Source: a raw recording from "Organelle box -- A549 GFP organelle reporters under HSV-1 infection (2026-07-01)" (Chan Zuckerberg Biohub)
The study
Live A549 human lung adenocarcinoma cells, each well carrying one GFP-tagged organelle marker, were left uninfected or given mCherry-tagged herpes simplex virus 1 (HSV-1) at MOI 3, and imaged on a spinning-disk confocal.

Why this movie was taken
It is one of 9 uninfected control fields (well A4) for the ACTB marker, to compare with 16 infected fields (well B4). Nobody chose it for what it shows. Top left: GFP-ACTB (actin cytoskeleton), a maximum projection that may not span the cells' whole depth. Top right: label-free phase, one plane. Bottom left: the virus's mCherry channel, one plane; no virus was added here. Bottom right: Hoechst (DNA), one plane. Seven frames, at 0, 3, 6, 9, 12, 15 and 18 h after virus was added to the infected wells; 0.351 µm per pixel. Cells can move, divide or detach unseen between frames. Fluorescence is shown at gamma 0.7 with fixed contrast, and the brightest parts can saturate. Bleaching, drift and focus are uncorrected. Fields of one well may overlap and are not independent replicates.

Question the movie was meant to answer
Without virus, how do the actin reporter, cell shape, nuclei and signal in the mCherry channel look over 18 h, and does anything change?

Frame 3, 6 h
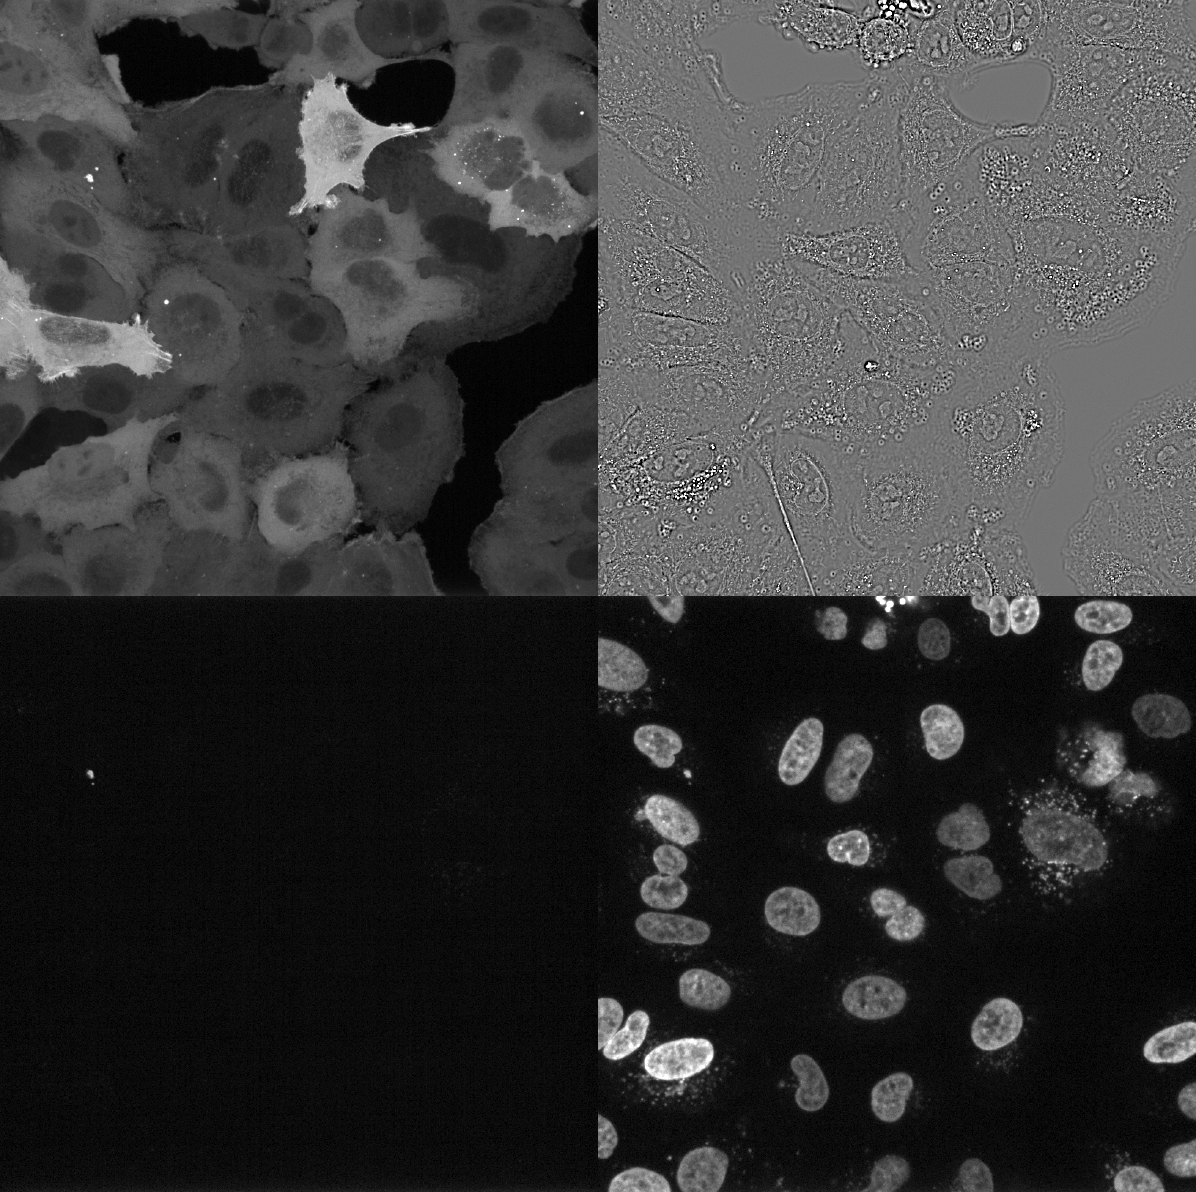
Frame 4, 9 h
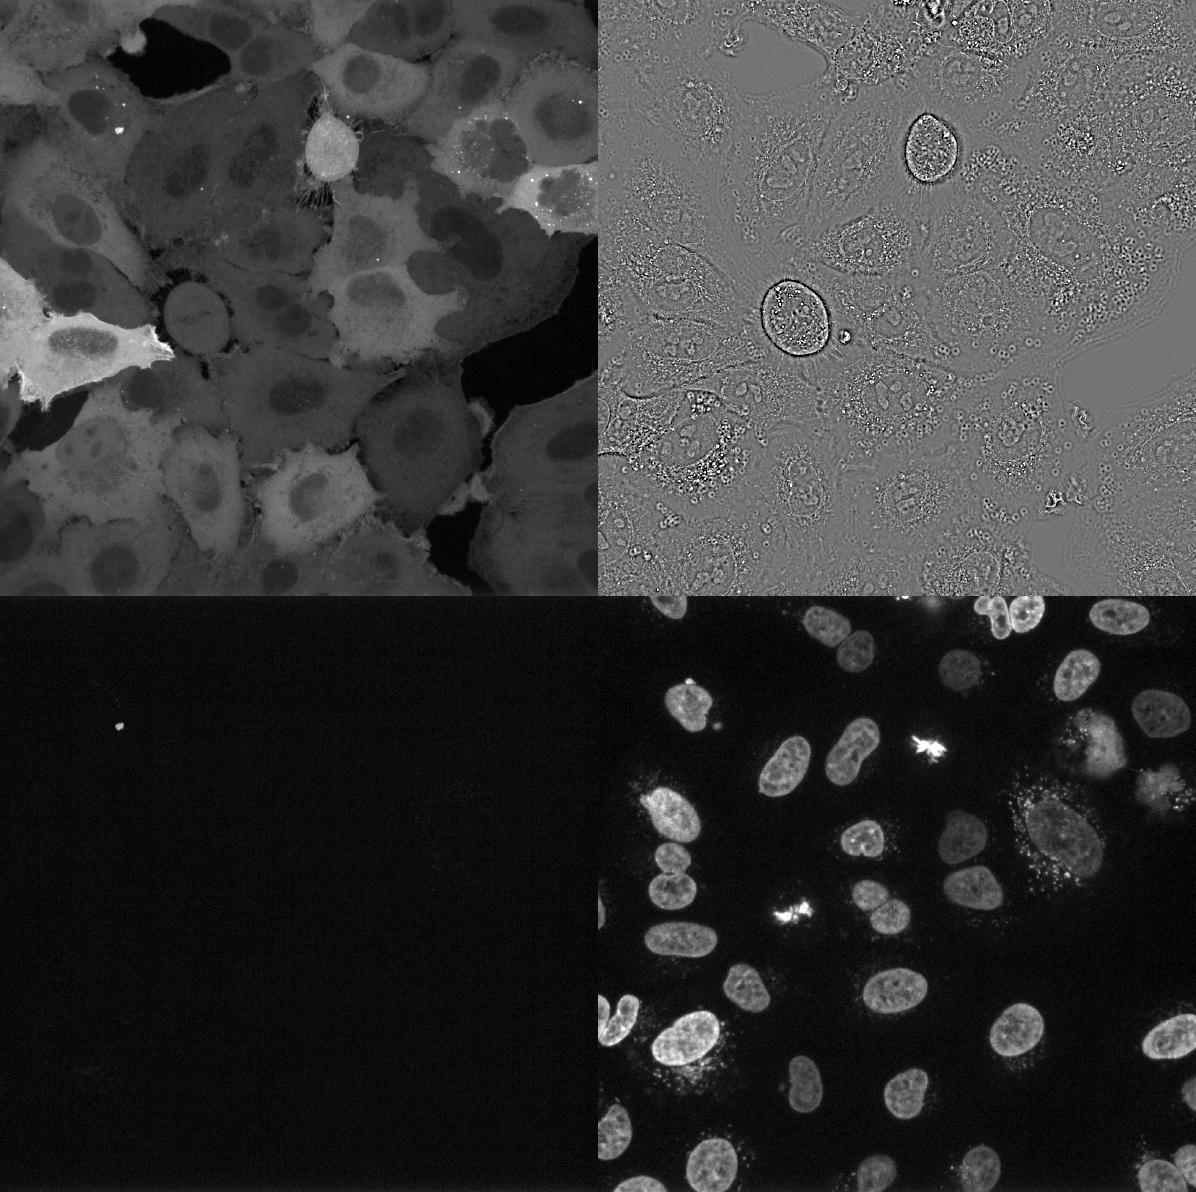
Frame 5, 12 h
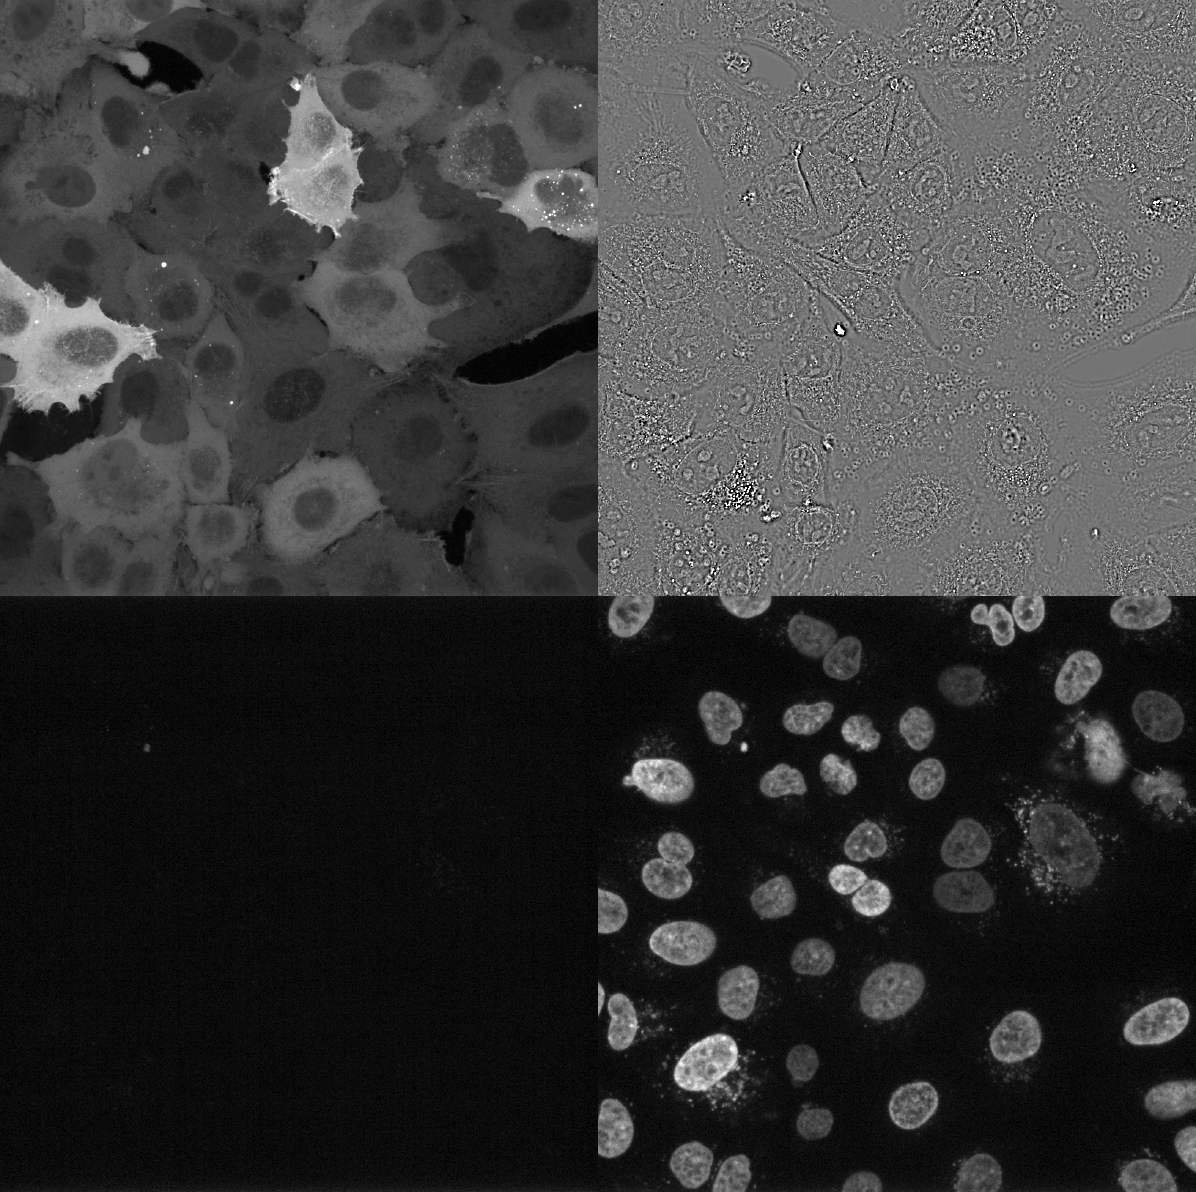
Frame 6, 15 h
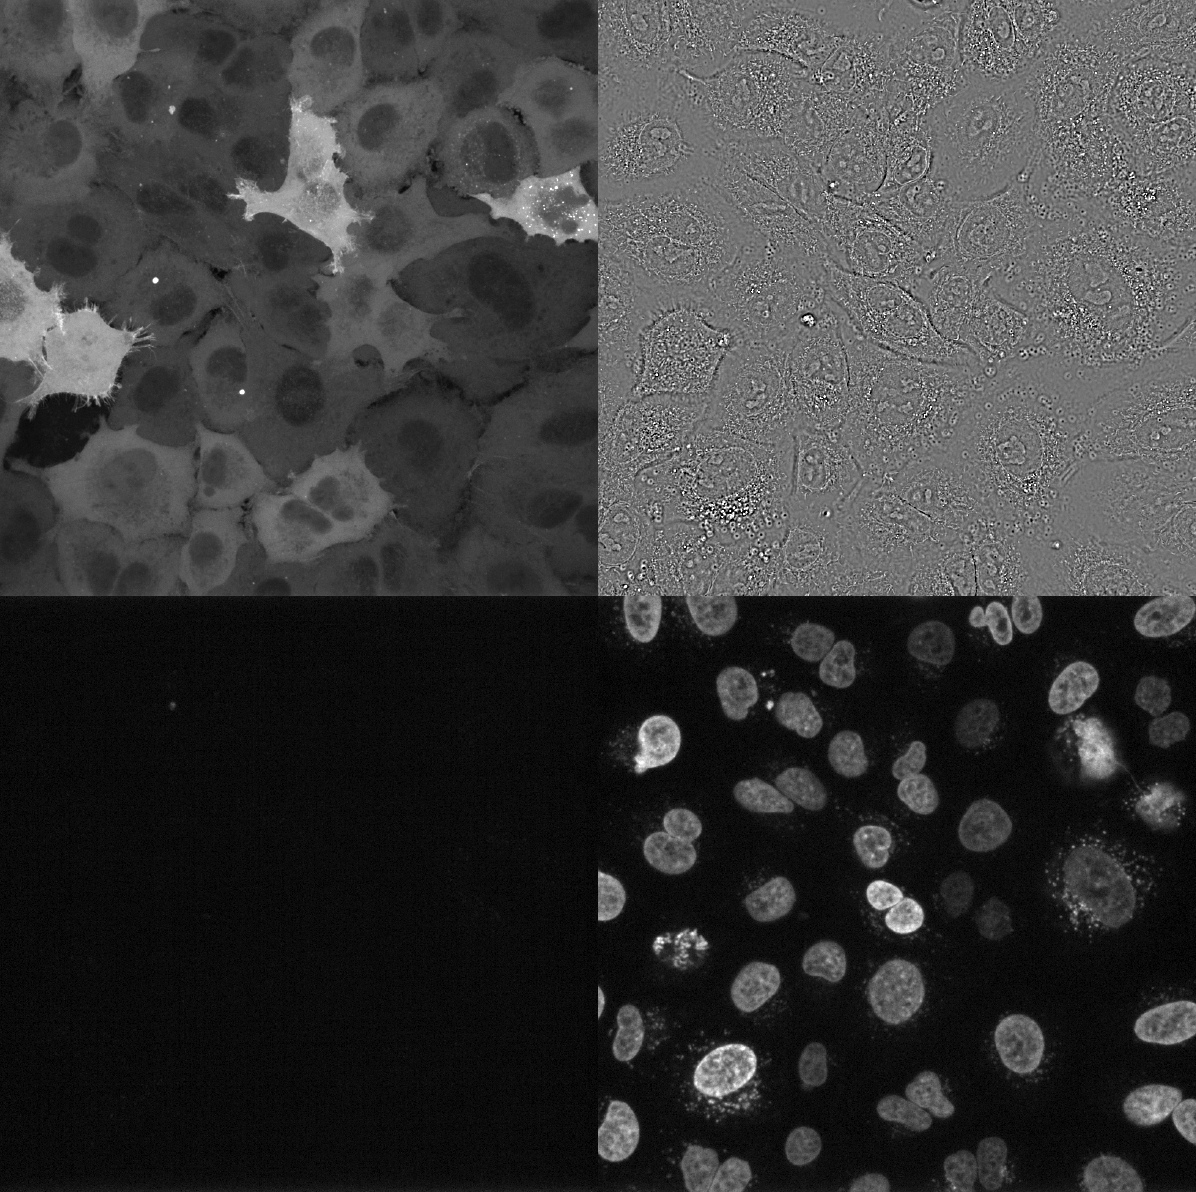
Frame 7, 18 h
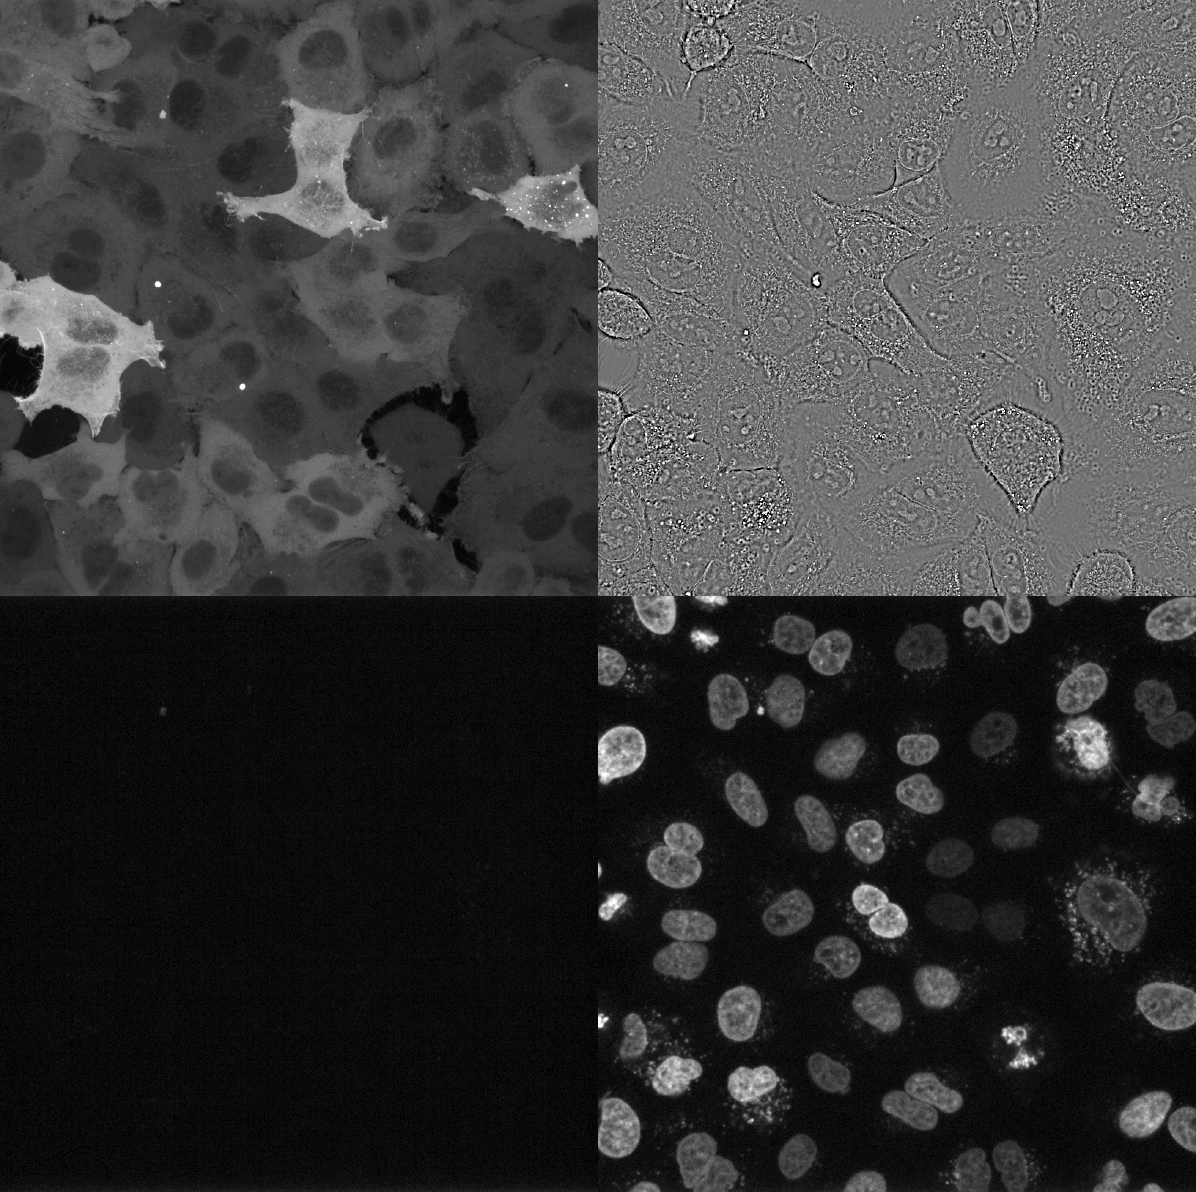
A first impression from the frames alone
A Hoechst-positive thread joins two separating nuclei for at least 9 h. Seen: a thin thread spans the gap at 9, 12, 15 and 18 h while the nuclei remain lobed and lie in distinct GFP territories. It was first noted only after the nuclei had drawn apart. Established: chromatin bridges can persist through interphase in human cells, and actin can stabilise them. Inference: late stretching of a persistent bridge, possibly resolving the earlier dumbbell as a faulty division. Aligned dye puncta or overlapping thin cytoplasm could mimic a thread.

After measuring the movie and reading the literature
DNA thread joins two nuclei for hours
In one of six movies of lung cancer cells, one pair of nuclei, probably sisters from a faulty division, stays joined by a thin DNA-stained thread in all four frames from 9 to 18 h, a kind of lasting DNA bridge that is already well described.

What could not be tested comes first. With frames three hours apart and Hoechst in one plane, the parentage of the two nuclei, the thread's identity as chromatin and its cause are inferred. No lamin, BAF or F-actin marker exists here.

When chromosomes fail to part cleanly, DNA can be left strung between daughter nuclei. In this uninfected A549 field, one pair of nuclei is joined by a thin Hoechst line in four of four frames from 9 to 18 h. Its contrast exceeds every one of over a thousand randomly moved copies of its path in each frame. Against sideways-shifted copies in its own neighbourhood it wins at 9, 12 and 15 h, but at 18 h one of ten copies equals it, so that frame rests on the visible line. It meets both nuclei and does not resolve into puncta, which were the reader's refutation tests.

At 0 h a waisted cell with DNA near its waist lies in the same place; at 3 h two touching nuclei lie within one evenly bright GFP outline. A persistent chromatin bridge from a faulty division is the best account (inference, 0.88). The bridge is invisible at 3-6 h because the nuclei touch.

Parts of the reader's account need narrowing. The span goes 7.5, 6.3, 12.2, 13.5 um: longer, but not steadily. Only the south-east nucleus clearly stays lobed; the north-west one becomes oval. Actin stabilisation is unsupported: reporter at the bridge bases ranges from the 28th to the 84th percentile of its surroundings. GFP on the line is raised at 12 h only, so dye in a thin cytoplasmic strand is unlikely but not excluded.

The reporter in this one pair diverges from 1.12-fold to 2.59-fold over 9-18 h, while two likely sister pairs stay within 10%. Sealed cytoplasms around a persisting thread would explain it; spreading, synthesis and the projection could contribute.

None of five other movies shows a lasting thread, by a search that found all four known frames within the 60 inspected candidates. Two of three other control fields each show a mitotic DNA bridge, with none visible three hours later; in one of them touching nuclei could hide it.

No paper accompanies the record. The nearest work, PMC7347108, reports induced bridges with a median lifetime of about 10 h, and PMC10131833 states 3-20 h. What remains is a spontaneous example in A549 with an ordinary lifetime. Dye or light as its cause cannot be excluded. The thread is real; interest is modest.

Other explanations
1. Aligned dye puncta. For: puncta surround both nuclei, and at 18 h a shifted path through that neighbourhood scores as high as the thread. Against: a continuous narrow line in four frames as the nuclei move; the puncta fields in the detector's top 60 look different. Probability 0.05.

2. Thin cytoplasm, membrane fold or cell border taking up dye. For: the line crosses near the GFP boundary, and at 12 h GFP on the line is raised (27.5 against a local maximum of 7.7). Against: not at 9, 15 or 18 h (-9.5, -32.2, 2.7), and phase shows no line beyond local variation. Probability 0.04.

3. Envelope tube with little DNA, or a Hoechst-positive strand between non-sister nuclei. Not separable without markers and tracking. Probability 0.03.

4. One binucleate cell. It would not remove the bridge. Against at 9-18 h: reporter ratio rising to 2.6. Possible at 3 h.

5. Bleed-through, drift or splicing. Against: no matching GFP line in 3 of 4 frames, none in phase; nearby nuclei track smoothly.

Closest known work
Nearest: PMC7347108 (Umbreit 2020; passages opened). Live imaging of induced bridges: median lifetime about 10 h after mitosis, bulky bridges lasting many hours into interphase, and bridges in less motile lines rarely breaking before the next mitosis. Differs: induced bridges, GFP-BAF. Left as new here: only a spontaneous single example in uninfected A549 with Hoechst, 6-14 um.

PMC10131833 (passages opened): states that extended bridges stay intact 3-20 h. Same duration; other cells.
PMC8505897 (passages opened): 9.79% of G1 cells had bridges versus about 83% in early anaphase; some break in mitosis, some persist.
PMC12528419 (passages opened): nuclei on bridges are deformed and under tension; actin patches at the bases. No consistent patch seen here.
PMC12940321 and PMC8160109 (passages opened): reviews of bridges, abscission delay and actin patches.
PMC10509460 (not opened; abstract only): SiR-Hoechst plus light causes anaphase bridges; a different dye, but a possible cause here.

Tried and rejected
- First path trace: background SD wrong at 15 and 18 h because a nucleus entered the box; its "fraction above" values there (0.0) are invalid. Redone with median-based background.
- First detector montage stopped at rank 24 and held only one of four known thread frames; extended to 60.
- Local shifted-path test: went against uniqueness at 18 h; raised GFP on the line at 12 h.
- Steady stretching rejected: the length dips at 12 h.
- "Both nuclei remain lobed" narrowed: only the south-east one clearly does.
- Actin stabilisation: no consistent GFP enrichment at the bases.
- Unequal DNA content (about 2.6-3.1:1) not claimed: one Hoechst plane, different focus.
- Display and projection: Hoechst and phase are single planes, so projection did not make the thread, though a plane can hide part of it. GFP is a projection and can mix cells at the border, so territories and ratios are less secure. Resizing and gamma smooth faint signal and could merge close puncta; frames are not averaged in time.

